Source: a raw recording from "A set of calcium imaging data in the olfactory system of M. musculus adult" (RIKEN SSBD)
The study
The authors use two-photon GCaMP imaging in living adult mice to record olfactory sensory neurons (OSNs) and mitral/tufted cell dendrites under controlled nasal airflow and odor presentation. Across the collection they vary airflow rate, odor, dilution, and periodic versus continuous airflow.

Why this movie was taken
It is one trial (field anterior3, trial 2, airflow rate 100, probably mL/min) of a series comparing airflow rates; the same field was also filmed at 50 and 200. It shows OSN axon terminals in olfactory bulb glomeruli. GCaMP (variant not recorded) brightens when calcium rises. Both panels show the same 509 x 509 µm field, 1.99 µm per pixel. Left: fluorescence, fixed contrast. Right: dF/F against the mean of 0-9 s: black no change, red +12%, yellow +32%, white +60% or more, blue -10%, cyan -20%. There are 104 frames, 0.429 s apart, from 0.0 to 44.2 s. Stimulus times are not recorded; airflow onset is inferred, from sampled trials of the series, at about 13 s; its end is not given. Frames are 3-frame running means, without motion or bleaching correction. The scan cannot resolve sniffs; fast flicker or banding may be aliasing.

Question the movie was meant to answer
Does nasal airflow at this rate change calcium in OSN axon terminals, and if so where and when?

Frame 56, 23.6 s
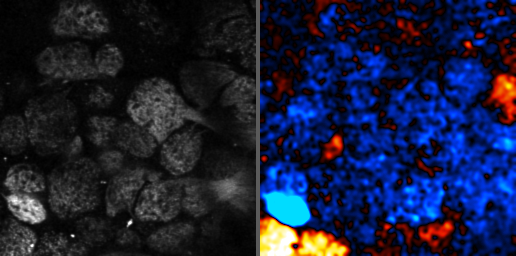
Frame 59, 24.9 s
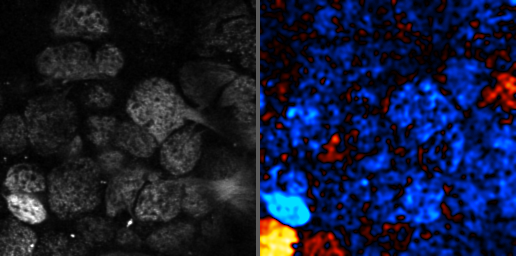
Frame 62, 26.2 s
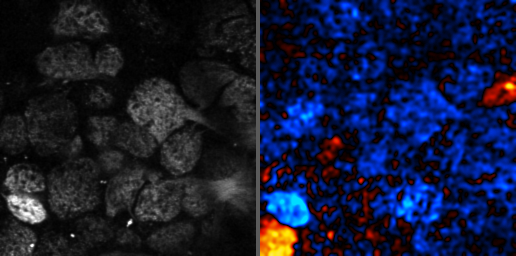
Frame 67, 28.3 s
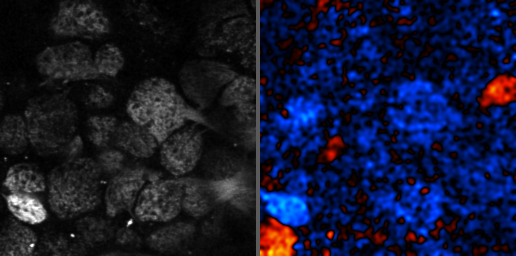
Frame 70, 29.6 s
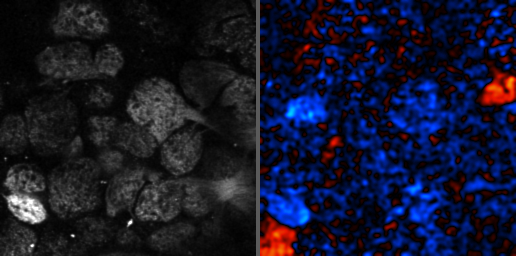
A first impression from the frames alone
One input regains strength after the shared drop and stays raised to the end. Seen: the edge terminals fall to about +8% around 25-26 s, rise to about +11-14% by 28-32 s, and still hold about +10% at 44.2 s. The part directly below returns to baseline, so the elevation contracts to a sharply bounded area. The level dips to about +6% near 42 s and recovers. Inference: renewal after a fall argues against leftover calcium or indicator decay. Persistent transduction, lasting odor or particle deposition, sniff-driven firing, or relief from presynaptic inhibition could sustain it. It may be a brief memory of airflow in one receptor channel.

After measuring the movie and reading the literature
One glomerulus stays active after airflow stops
In one field of a mouse's smell centre, 1 of 11 airflow-responsive patches of nerve endings stayed clearly brighter than before to the end of all three recordings opened, probably about 20 seconds after the air stopped, but there was no recording without airflow and the cause is unknown.

No zero-flow, filtered-air or respiration record exists, so spontaneous drift, odorant contamination and breathing cannot be excluded. What follows is what the pixels show without them.

Olfactory sensory neurons that share a receptor send their axons to the same glomerulus, so a sharply bounded change points to one receptor channel. The first reader saw an input at the right edge dip, recover and stay raised to the end of the rate-100 movie. The decoded display agrees: +6.8% at 24.5-26.5 s, +10.9% at 28-32 s, +9.5% in the last frame.

The late elevation is the strong part. It averages 18.5% over 28-44 s, against a maximum of 8.2% among 116 tiles elsewhere. Among 11 regions chosen only by their response at 14-16 s, 1 stays up in 3 of 3 movies. Local motion is at most 0.2 pixel in any movie, and brightness scales with each pixel's baseline, unlike added haze. The 3-frame running mean spans about 1.3 s and cannot create this plateau; taking every third frame leaves it intact. The outline was drawn on the rate-200 movie, so that movie's amplitude is partly circular.

Two measurements limit it. At rate 50 the input was already climbing 3.9% per 10 s before the airflow, so drift could account for much of that trial's elevation; the slopes at 100 and 200 were slightly negative. And the end of the airflow, about 24 s, is plain only at rate 200. At 50 and 100 the steepest fall is at 15.9 s, just after the peak, with a smaller fall near 24 s. 'About 20 s after the flow' is thus an inference from a shared protocol.

A strongly driven neighbouring region decays with tau 4.2-5.9 s in all three movies, against 30 s at 200 and longer or unconstrained values at 50 and 100 for this input, so a slow indicator alone is unlikely.

The 'renewal' is weaker. After ring subtraction it appears in 2 of 3 movies and not at rate 200. Its size lies inside the tile null, the slope measure does not exceed baseline swings at rate 100, and part of the dip is a regional darkening. Slow waves on a plateau describe it better.

The cause is untested. Slow clearance of an odorant is the ordinary account; lasting mechanical transduction, altered inhibition and breathing remain. 'Memory of airflow' is not shown. The nearest paper opened reports persistent post-odour activity in mitral/tufted dendrites. What is left as new is persistence in one sensory input after airflow, in one field. The likely source paper could not be opened and may plot it.

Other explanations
1. Persistent transduction or firing after mechanical drive (about 15%). For: restricted to one input. Against: most other responsive regions return to baseline; no odour-free control.

2. Change in presynaptic inhibition or breathing (about 15%). For: irregular slow waves at 50 and 100; a second small glomerulus at rate 200 falls to 11% at 24-26 s and returns to 20%. Against: restricted to one or two glomeruli; no respiration record.

3. Spontaneous slow drift of this input (about 10%). For: no zero-flow trial; at rate 50 the edge glomerulus already climbs 3.9% per 10 s before airflow, which if continued would account for much of its late 17%. Against: pre-airflow slope is -2.2 and -0.5% per 10 s at 100 and 200, and 50 also keeps 13.5-18% after ring subtraction.

4. Motion, focus, haze or bleaching (about 5% for the elevation). Against: shift, slope and ring tests. Regional darkening and recovery does contribute to the dip at rate 100.

5. Slow indicator or leftover calcium alone (about 5%). For: plain decline at 200. Against: fast decay elsewhere in the same movies.

The remaining 5% is left to causes not listed. Carry-over between trials cannot be judged: if the file numbers 1-3 give their order, baseline relative to the glomerulus below was 1.005, 1.095, 1.068.

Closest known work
Nearest: PMC13066794 (opened, passages): after odour offset, mouse mitral/tufted glomerular dendrites and locust neurons carry odour-specific activity that persists long afterwards. Same: glomerulus-specific activity outlasting the stimulus. Different: odour, postsynaptic dendrites, and nearly exclusive ON and OFF ensembles. Left as new: persistence in one OSN input after airflow, in 1 of 11 regions of one field.

PMC6597857 (opened, passages): small transients after odour ends attributed to incomplete clearance. Same: a clearance explanation. Different: brief, odour.

PMC7378796 (opened, passages): OSN terminal calcium locks to sniffing without odour. Does not address persistence in the passages read.

PMC12506969 (opened, passages): mice discriminate airflow; bulb interneuron imaging. No OSN after-response in the passages read.

PMC3578271 (opened, passages): transient OFF responses in juxtaglomerular neurons.

PMC4585128 (opened, passages): adaptation for minutes after a 30 s odour, opposite in sign.

PMC11021479 and PMC9352350 (opened for keywords): nothing on persistence in the passages returned.

PMC6596515 (airflow activity patterns in the bulb): not in the open collection.

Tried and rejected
Rigid registration: no material change. Synthetic shifts of 0.3-1 px: too small. Ring subtraction by left, top and bottom parts: elevation remains. Tile null: elevation far outside it, rebound not. Within-ROI slope: elevation holds, rebound at rate 100 within baseline swings. Every-third-frame test: elevation holds. Display excerpting: the full movie was measured on both panels; the fixed scale does not clip this glomerulus, and uncorrected detector offset shrinks rather than creates dF/F. Running mean over 3 frames (1.3 s) cannot create a 20 s plateau (inference). A two-dimensional image cannot exclude slow axial drift, but neighbours and texture argue against it. Rejected: strict rate ordering (50 and 100 about equal); a rebound common to all rates; my earlier statement that offset at 24 s is the steepest fall at rate 100 (true only within a restricted window).

